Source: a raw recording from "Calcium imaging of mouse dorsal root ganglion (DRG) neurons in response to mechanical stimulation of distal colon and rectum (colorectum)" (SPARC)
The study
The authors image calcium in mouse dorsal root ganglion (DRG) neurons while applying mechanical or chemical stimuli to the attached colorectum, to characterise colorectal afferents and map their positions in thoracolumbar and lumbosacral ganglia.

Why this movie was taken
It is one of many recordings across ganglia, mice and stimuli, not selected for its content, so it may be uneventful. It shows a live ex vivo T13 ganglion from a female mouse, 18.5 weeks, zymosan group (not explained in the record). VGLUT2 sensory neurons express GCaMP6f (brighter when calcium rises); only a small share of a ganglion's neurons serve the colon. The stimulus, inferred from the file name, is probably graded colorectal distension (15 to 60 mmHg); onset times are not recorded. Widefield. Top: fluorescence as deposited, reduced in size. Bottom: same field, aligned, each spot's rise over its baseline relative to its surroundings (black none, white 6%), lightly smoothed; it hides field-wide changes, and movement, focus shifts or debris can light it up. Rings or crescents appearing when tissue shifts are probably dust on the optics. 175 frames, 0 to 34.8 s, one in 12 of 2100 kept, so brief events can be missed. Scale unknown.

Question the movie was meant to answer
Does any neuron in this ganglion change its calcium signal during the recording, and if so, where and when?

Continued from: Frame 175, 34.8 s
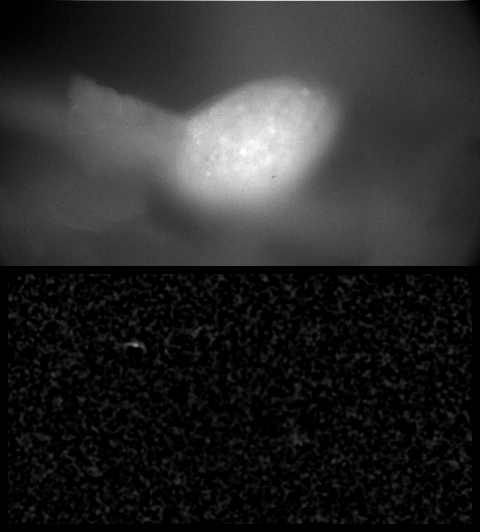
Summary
DRG neurons carry signals from peripheral endings to the spinal cord. When spikes invade a soma, calcium enters through voltage-gated channels and GCaMP6f brightens; pumping and buffering then let it dim. In this T13 ganglion most neurons stay quiet. A small neuron near the lower margin, on the nerve side, is already raised at 0.0 s and fades from about 2.6 s. It sinks, with small rises near 7 and 9.5 s, to its lowest level at about 13 s, climbs again from 14 s and then stays above that low level to the end. On top of this it peaks at about 15, 17.8, 23 (partly hidden by a shadow) and 25.6 s, and in its longest well-defined bout from 28.6 s to the end, strongest at 31.6 to 33.8 s. A central neuron is active once, from about 2.6 to 6 s, peaking at 4.0 s. A compact third cell, away from the nerve, shows rises of 1 to 2.5% near 1, 6.6, 9.2 and 19.2 s and from 21.2 to about 26 s. From about 20 to 24 s a loose body drifts through the bath and over the ganglion, shading somata without reporting calcium.

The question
Yes, partly answered. Two neurons clearly change their calcium signal: the lower-margin one repeatedly (high at 0.4 to 2.4 s, lowest near 13 s, high again at 31.6 to 33.8 s) and the central one once (peak 4.0 s). A third, away from the nerve, very probably does so several times, best seen at 9.2 and 21.8 to 25.0 s; its fluorescence rises with each event, and it does not follow the ganglion's slight shifts. A brief rise at 8.8 to 9.2 s between the centre and the lower edge, a faint spot at the upper edge and a broad patch away from the nerve are tentative. Edge signals on the attached tissue and the drifting body are not neuronal. The movie cannot say whether distension drove any response, whether these cells serve the colon, or what brief events fell between sampled frames.

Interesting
1. The lower-margin neuron never settles. It also fluctuates in three other recordings of this ganglion, two probably with distension and one with mucosal shear, so its activity is not tied to distension alone. It could be spontaneously active, perhaps sensitised, or respond to both stimuli, as muscular-mucosal afferents do in lumbosacral ganglia (PMC6513768). I am fairly sure of the recurrence, not of the cause. Recording before any stimulus, logging pressure, and then blocking the colonic nerve would separate these; lidocaine on a nerve has been used this way to unmask spontaneous firing (PMC11017743).

2. The central neuron starts just as the lower-margin neuron fades, fires only once, and is silent in those three other recordings. This could reflect different thresholds, or a chance spontaneous burst. I am fairly sure of the staggering, but one sequence proves nothing. In an earlier lumbosacral study, distension came in 5 s steps of 15 to 60 mmHg and a response had to rise 3% within 200 ms (PMC6513768); the neuronal rises here are slower in the sampled frames. Repeated identical distensions, analysed at the full frame rate, would test it.

3. The third cell stays raised for roughly five seconds from 21.2 s, longer than its earlier rises. It could be slow firing, prolonged calcium release from stores, or spread light from a deeper soma. I am fairly confident that it is a cell, and much less sure of the mechanism. Confocal imaging with a calcium-insensitive reference dye would exclude movement, and depleting stores would test the release idea.

